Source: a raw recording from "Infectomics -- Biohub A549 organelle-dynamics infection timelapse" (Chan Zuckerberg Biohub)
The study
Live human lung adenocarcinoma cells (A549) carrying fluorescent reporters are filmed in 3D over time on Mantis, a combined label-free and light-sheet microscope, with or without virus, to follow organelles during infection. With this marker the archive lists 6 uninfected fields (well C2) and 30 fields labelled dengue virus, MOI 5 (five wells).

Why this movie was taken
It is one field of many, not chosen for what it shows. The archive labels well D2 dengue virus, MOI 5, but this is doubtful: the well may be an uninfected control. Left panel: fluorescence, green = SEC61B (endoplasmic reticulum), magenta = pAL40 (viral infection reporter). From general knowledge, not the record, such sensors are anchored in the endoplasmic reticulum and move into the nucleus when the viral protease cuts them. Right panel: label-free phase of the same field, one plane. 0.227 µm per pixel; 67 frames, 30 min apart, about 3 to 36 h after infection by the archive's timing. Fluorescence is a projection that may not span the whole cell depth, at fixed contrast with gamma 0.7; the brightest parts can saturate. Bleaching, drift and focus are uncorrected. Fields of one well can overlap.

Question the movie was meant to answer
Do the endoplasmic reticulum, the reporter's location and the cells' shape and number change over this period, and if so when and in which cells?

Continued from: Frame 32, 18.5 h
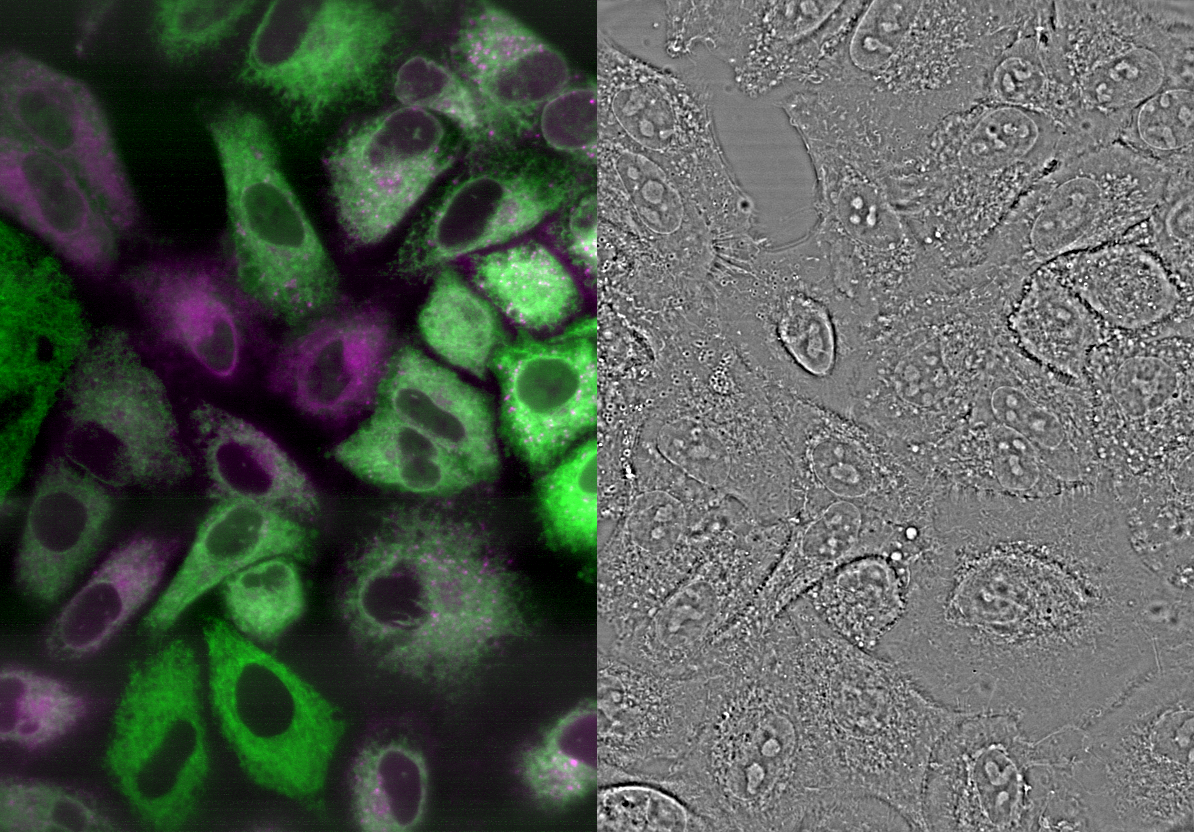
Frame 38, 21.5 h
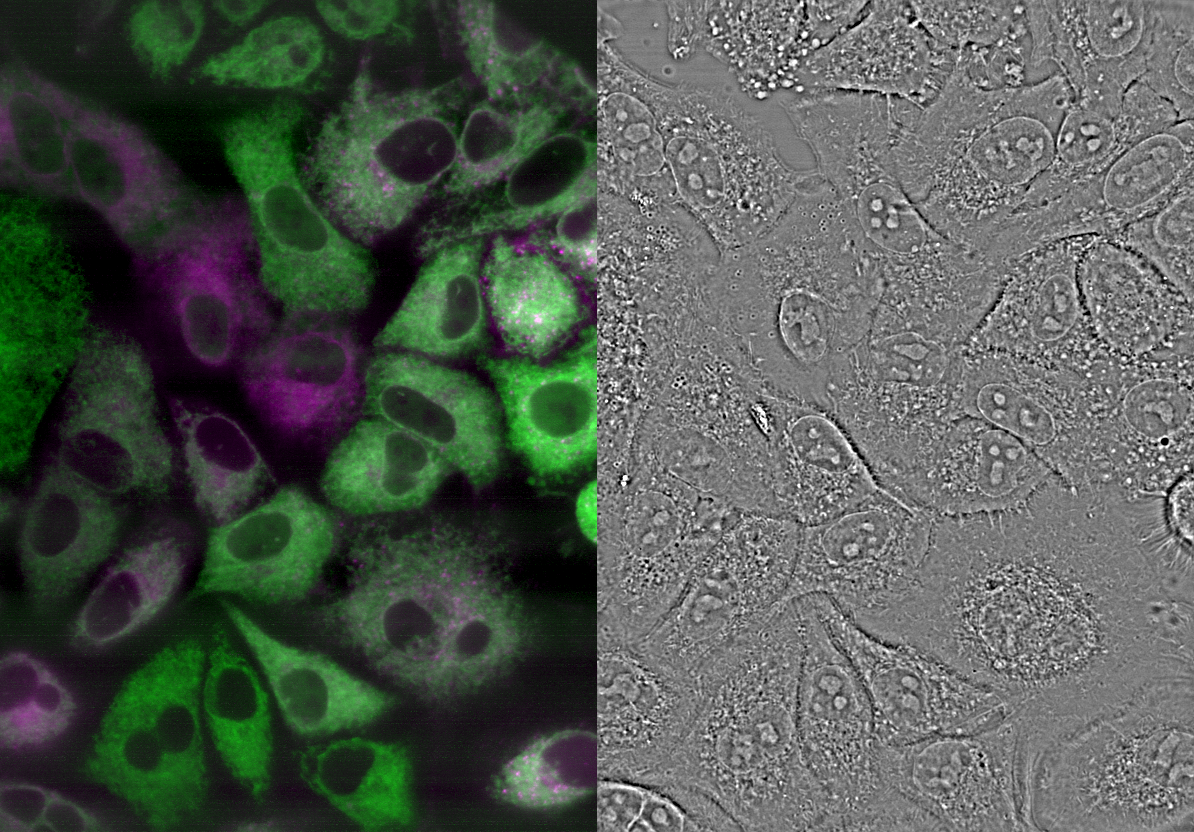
Division continues, and reporter cleavage is still undetected. The right-hand cell of the SEC61B-only pair rounds by 19.0 h with ER excluded from an irregular central bar, probably the metaphase plate. Two daughters replace it by 19.5 h and re-spread around clear nuclei. They carry little pAL40, so they are uninformative about protease. At the top, two neighbouring SEC61B-rich cells, spread at 20.5 h, round together at 21.0 h amid retraction fibres, the clearer one with irregular ER-free patches, probably around condensed chromosomes; by 21.5 h several flattening bodies lie there, probably daughters, though hard to assign. A bright right-edge cell has contracted amid retraction fibres, perhaps for mitosis.

The compact cell above the dividing one stretches into a tailed triangle, so its adhesion loss was reversible. The compact punctate cell's neighbour also re-spreads with a clear nucleus, while that cell remains undivided.

In the large flat cell, a second pAL40-poor compartment appears intermittently from 19.5 h and is distinct by 21.5 h. My simple-folding reading was too narrow: a lobed nucleus spanned by ER, or two nuclei, is possible. Clear interphase nuclei stay pAL40-poor.

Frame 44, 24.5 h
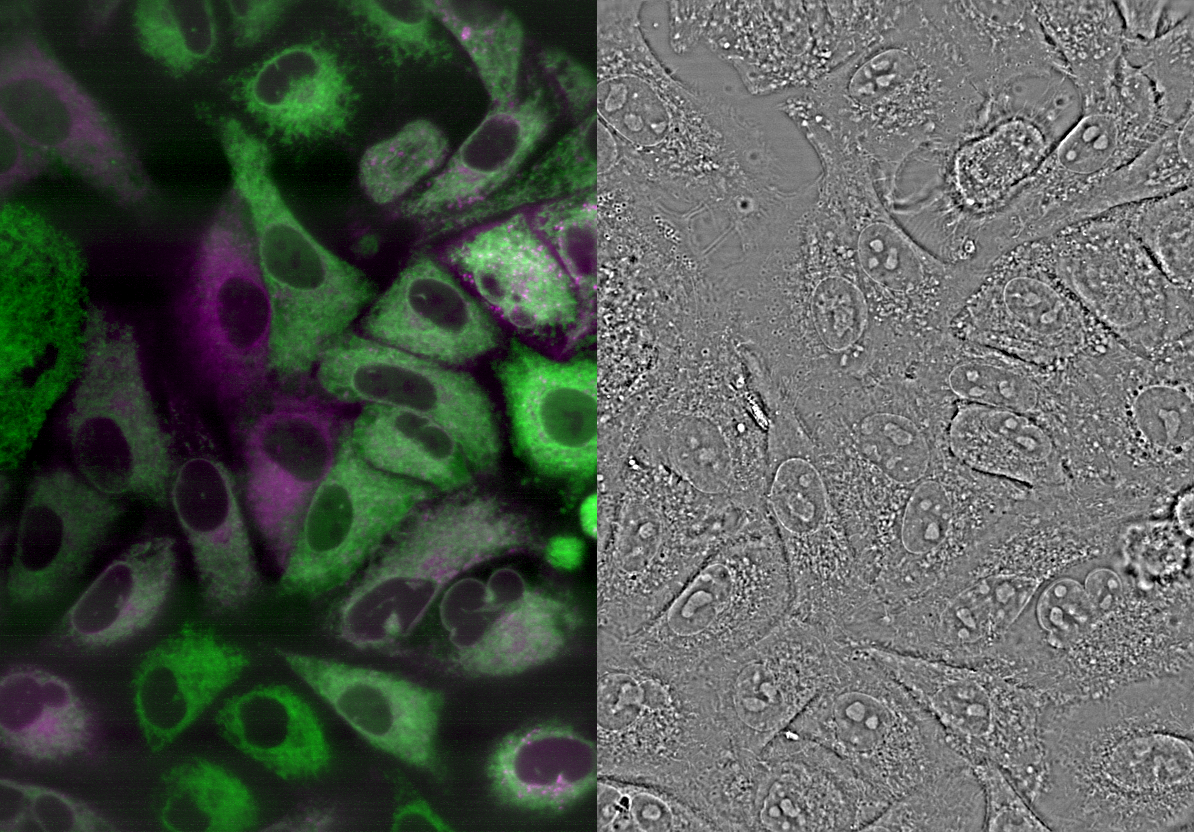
Division continues, and reporter cleavage is still undetected. The large flat cell below the cluster rounds by 22.0 h, its two pAL40-poor compartments replaced by one irregular central gap, probably where condensed chromosomes keep ER out. By 22.5 h it has become two unequal bodies, the smaller one blebbing, and by 23.0 h two re-spreading daughters. It did therefore enter mitosis, later than its earlier nuclear lines suggested. Both daughters rebuild large, lobed nuclei cut by marker-lined folds, one with a small round side compartment by 24.0 h. Imperfect segregation or a polyploid parent could explain this, but connected lobes remain possible. Both nuclei exclude pAL40.

The SEC61B-only cell with two nuclear compartments rounds at 22.5 h and gives two daughters by 23.0 h. At the upper right, a flat cell shows nuclear lines at 24.0 h, then rounds by 24.5 h without a clear nucleus, probably for mitosis.

The contracted right-edge cell gains a small, blebbing neighbour, perhaps a daughter or a dying fragment. The compact punctate cell, still undivided, now shows several dark compartments, either nuclear lobes or vacuoles.

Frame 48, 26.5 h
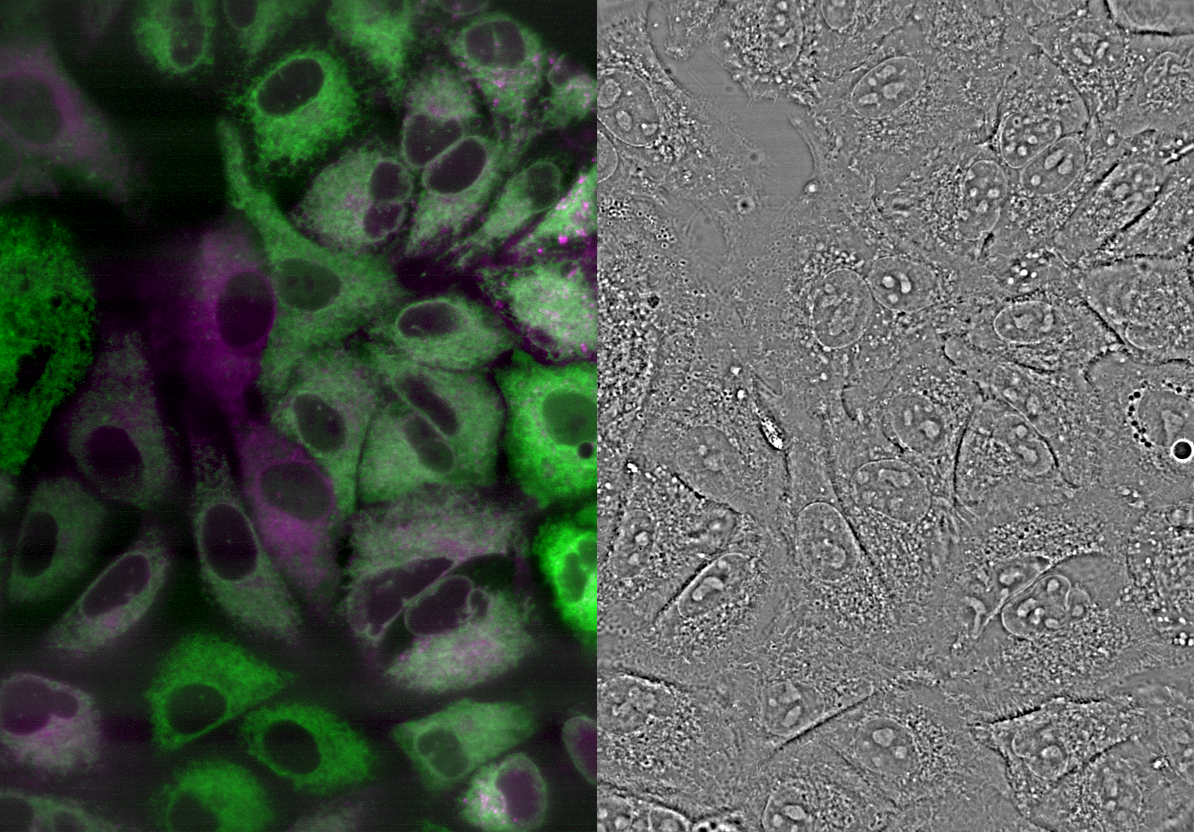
Division continues, and reporter cleavage is still undetected. The upper-right cell that rounded at 24.5 h was mitotic: two daughters replace it by 25.0 h and flatten around pAL40-poor nuclei, one of them bilobed by 26.5 h. At the lower right, a flat pAL40/SEC61B cell loses its clear nucleus at 25.0 h, forms two rounded bodies by 25.5 h and re-spreads as daughters by 26.0 h. In the upper right corner a punctate cell pulls out of view by 25.0 h, and two compact punctate bodies lie there at 25.5 h, re-spreading around clear nuclei, probably its daughters. The small blebbing body at the right edge gives way to a spreading, SEC61B-rich cell, favouring a daughter over a dying fragment.

In the large lobed-nucleus pair, the round side compartment blends into the main nucleus by 25.5 h, supporting connected lobes over a separate micronucleus. The lower mainly pAL40 cell slides down past a SEC61B-rich neighbour moving up; its nucleus stays dimmer than its cytoplasm.

A round body that excludes ER enlarges beside the bright right-hand cell's nucleus. It is dark in phase, like the earlier vacuoles and unlike the bright nucleoli, so a fluid vacuole is more likely than a lipid droplet. The compact punctate cell remains undivided, its compartments shifting and largely obscured by 26.5 h.

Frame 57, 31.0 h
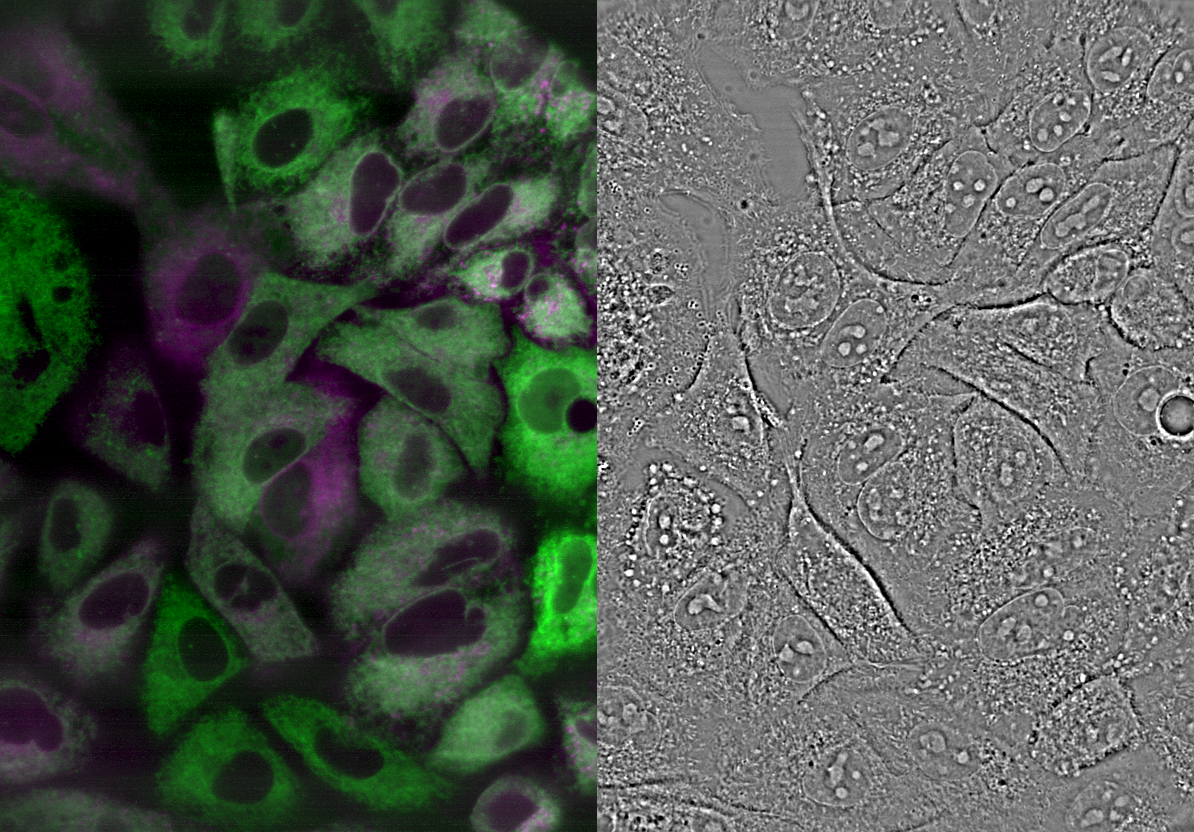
The compact punctate cell, as best I can follow it, finally divides, so its long delay was neither permanent arrest nor terminal stress. It shrinks and rounds by 29.5 h around an irregular marker-poor centre, probably condensed chromosomes. Two small cells replace it by 30.0 h and flatten by 31.0 h, each with a pAL40-poor nucleus. Both inherit reporter puncta.

The dark body in the bright right-hand cell roughly doubles in diameter and presses against the nucleus. Steady growth and exclusion of both markers fit a swelling fluid vacuole; one such cell is not evidence of infection.

The upper SEC61B cell seems to lose its tail: by 31.0 h a short ER-containing remnant lies apart from it, probably torn off as the body moved away. To the lower left, refractile vesicles ring one cell's nucleus, perhaps lipid droplets or endolysosomes. The lower mainly pAL40 cell extends between its neighbours, its nucleus still dimmer than its cytoplasm. Reporter cleavage remains undetected.

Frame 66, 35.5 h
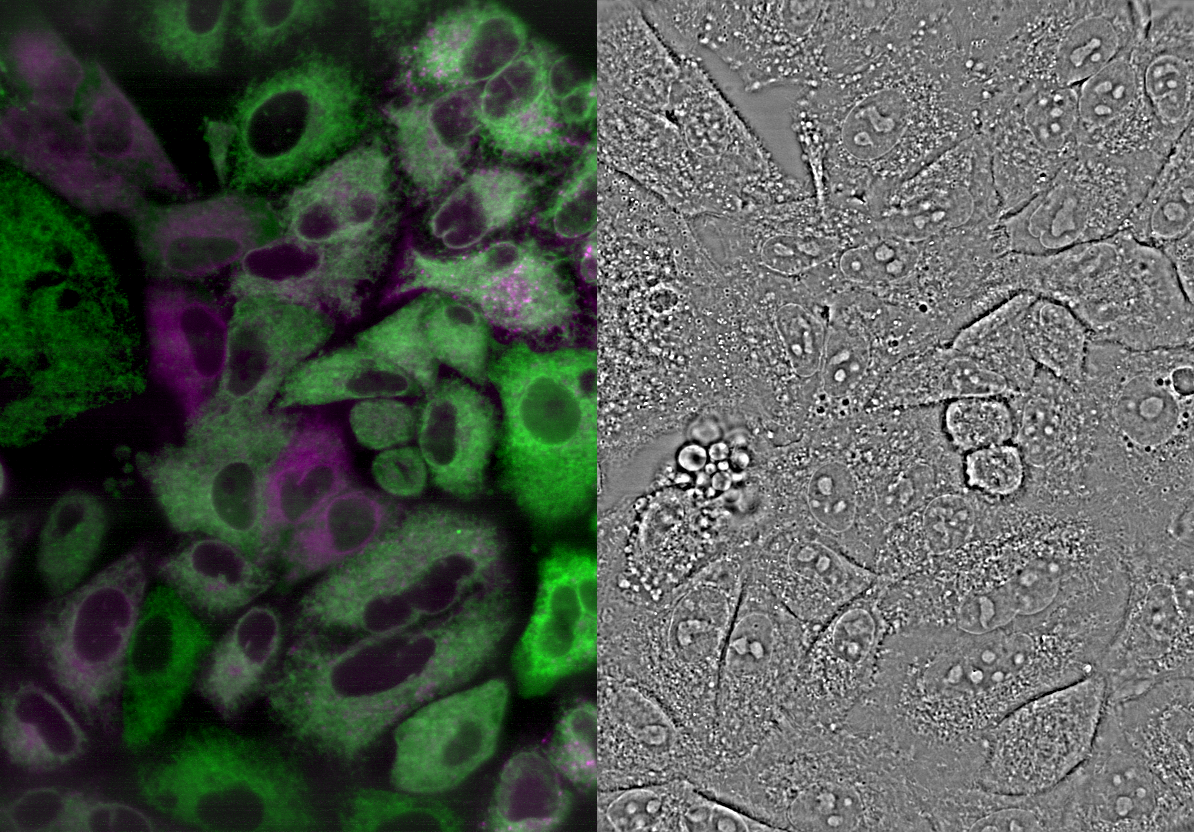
Division surges, one cell dies, and reporter cleavage remains undetected. The tapered lower cell and both central mainly pAL40 cells round and divide by 33.0 h. Three adjoining SEC61B/pAL40 cells divide in turn, giving pairs by 32.0, 34.0 and 35.5 h; the last pair follows a rounded stage with an irregular marker-poor centre, probably condensed chromosomes. An upper-left mainly pAL40 cell contracts at 34.5 h, its nucleus replaced by a ragged pAL40-poor gap, and two bodies lie there by 35.0 h, re-forming nuclei by 35.5 h. A left-edge cell also rounds at 32.5–33.0 h and re-spreads around a clear nucleus, any sister lying out of view. Daughters that have re-spread around clear nuclei again hold pAL40 mainly outside them.

At the left, a weakly labelled pAL40 cell contracts by 32.0 h, rounds, then breaks into refractile blebs from 34.5 h with only faint marker left. No daughters emerge, so this is probably apoptosis; one death does not implicate virus.

The compact punctate cell's two apparent daughters, still separate at 31.5 h, look like one spread body from 32.0 h, with two dark compartments at 32.5–33.5 h and no visible boundary, so my claim of completed division is less secure: they may overlap, or cytokinesis may have regressed. The dark body in the bright right-hand cell moves off its nucleus and looks smaller, though the field edge may hide part of it.

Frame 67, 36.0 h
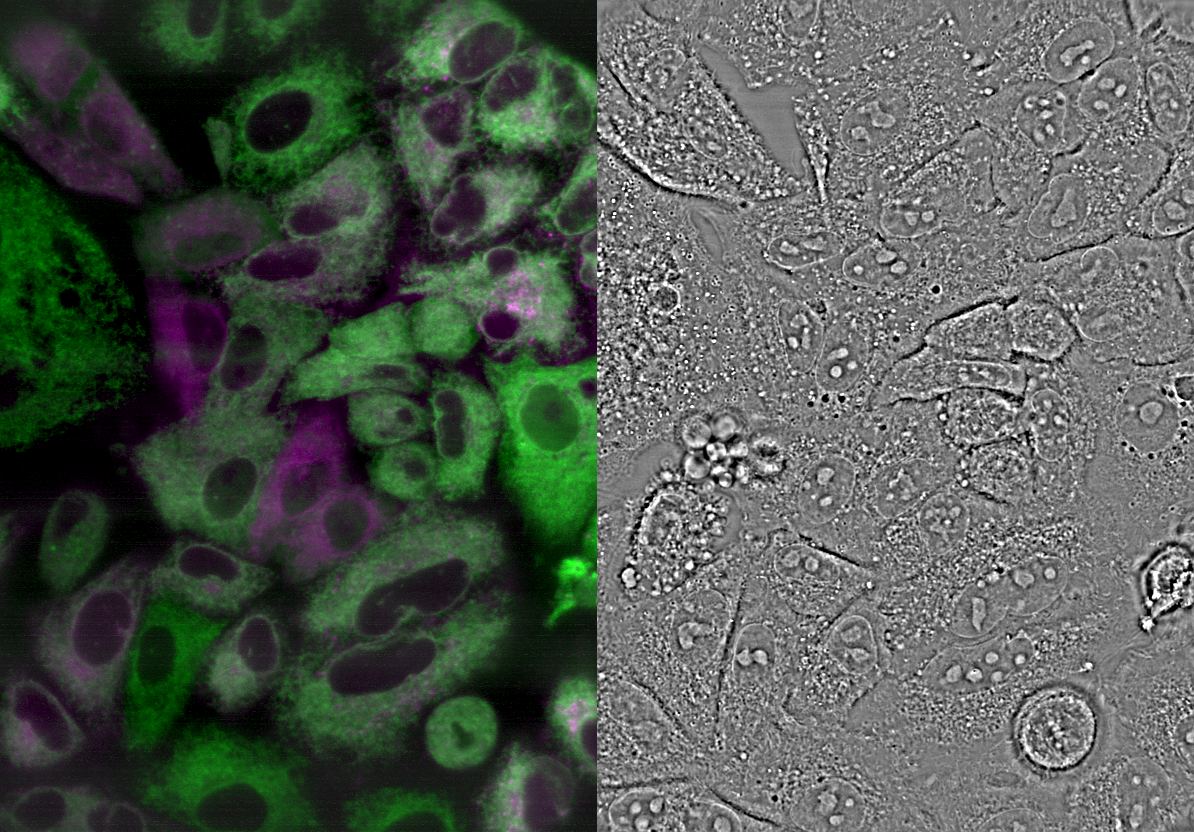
Cells are still dividing at the end of the record, and reporter cleavage remains undetected. The two small round daughters below the central cluster flatten within half an hour, and small marker-poor nuclei emerge in both as ER and nuclear envelope re-form after division. The flat lower-right cell rounds up, its nucleus replaced by a small irregular gap that excludes SEC61B, probably condensed chromosomes in mitosis.

The bright SEC61B cell at the right edge collapses into a ragged body trailing a stub. Without daughters or later frames, mitotic rounding, abrupt detachment and early death remain open.

The compact punctate cell's spread body now shows two well-separated dark compartments flanking its pAL40 puncta. If these are nuclei, overlapping daughters or a binucleate cell would fit, though vacuoles are possible.

Clear interphase nuclei still exclude pAL40. In fields from wells D3 and D4 of the same experiment, most pAL40-positive nuclei had instead become brighter than their cytoplasm from about 13 h, so the assay can report protease. By 36 h, ER and shape changes here follow mainly division and migration, as expected of an uninfected well, although very sparse infection cannot be excluded.

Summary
These A549 cells behave as a motile, dividing epithelial population whose ER is repeatedly reorganised by spreading and mitosis. At 3.0 h they lie around open substrate, with SEC61B-marked ER dense around nuclei and networked at thin edges. pAL40, probably ER-tethered, rims the nuclei. Cells migrate behind ruffles, and from about 4.5 h they round one after another, leaving retraction fibres. Their ER is kept off a central zone, probably chromosomes and spindle, and daughters usually rebuild clear nuclei within about an hour, as after the 7.0 and 10.5 h roundings. Divisions cluster at 10.5–13 h and 31–35.5 h, occur between these bursts as well, and continue at 36.0 h. Some sisters separate and exchange neighbours, and the open substrate, more than a quarter of the field at 3.0 h, has almost all filled by 21.5 h. One left-hand cell probably dies by apoptosis at 32–35 h. A right-edge cell collapses at 36.0 h, outcome unknown. Through all this, pAL40 returns outside the nucleus after mitosis.

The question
ER and shape change throughout, chiefly in migrating and dividing cells (7.0–8.0, 10.5–13.0, 22.0–23.0 and 31–35.5 h). Cell number roughly doubles by eye, from about 20 to more than 40 at least partly in view, through division with some migration across the field edges. pAL40 shows no sustained nuclear shift: in measurable nuclei its median level stays at about 0.4–0.6 of the surrounding cytoplasm from 3.0 to 36.0 h, and the central mainly pAL40 cells keep clearly dim nuclei late on. Even signal in rounded cells is uninformative, as are SEC61B-only cells. Fields from wells D3 and D4, labelled dengue, show what a response looks like: similar cytoplasmic pAL40 at 3 h, then more reporter in the nucleus than the cytoplasm in over half of measured nuclei from about 13 h, with ER gathering into compact masses beside nuclei and later cell deaths. A comparable sensor held at the ER enters the nucleus when dengue protease cuts it [PMC5697845]. None of this happens here, and the field's reporter behaves as in a C2 control field. The D2 field therefore looks uninfected despite its label. One field cannot prove the whole well was, and very sparse infection remains possible; a row C field labelled dengue (C4) also lacks the shift, so label and infection need not agree.

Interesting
1. Marker-lined folds cross several nuclei before division (10.0–10.5, 12.0–12.5, 24.0–24.5 h), yet in the large flat cell they came and went for hours before its 22.0 h mitosis. They could be early prophase folds or standing invaginations of a lobed, perhaps polyploid, nucleus. Confidence: moderate. Test: 3D imaging with lamin and DNA markers and a cell-cycle reporter.

2. The compact punctate cell stayed undivided until about 30 h; its two apparent daughters were separate until 31.5 h, then looked like one body from 32.0 h, with two dark compartments at 36.0 h. Delayed mitosis followed by failed cytokinesis would produce a binucleate cell, but overlapping daughters or vacuoles remain possible. Confidence: low. Test: membrane and histone labels with faster imaging.

3. Marker-excluding vacuoles, dark in phase and so probably fluid-filled, came and went within about an hour in one cell (8.0–8.5 h), while another vacuolated cell divided at 12.5–13.5 h and a third grew one large body from about 25 h. Macropinocytosis is plausible for the brief ones. As they occur without reporter cleavage, vacuoles are a poor sign of infection here. Confidence: low to moderate. Test: dextran uptake with and without a macropinocytosis inhibitor.

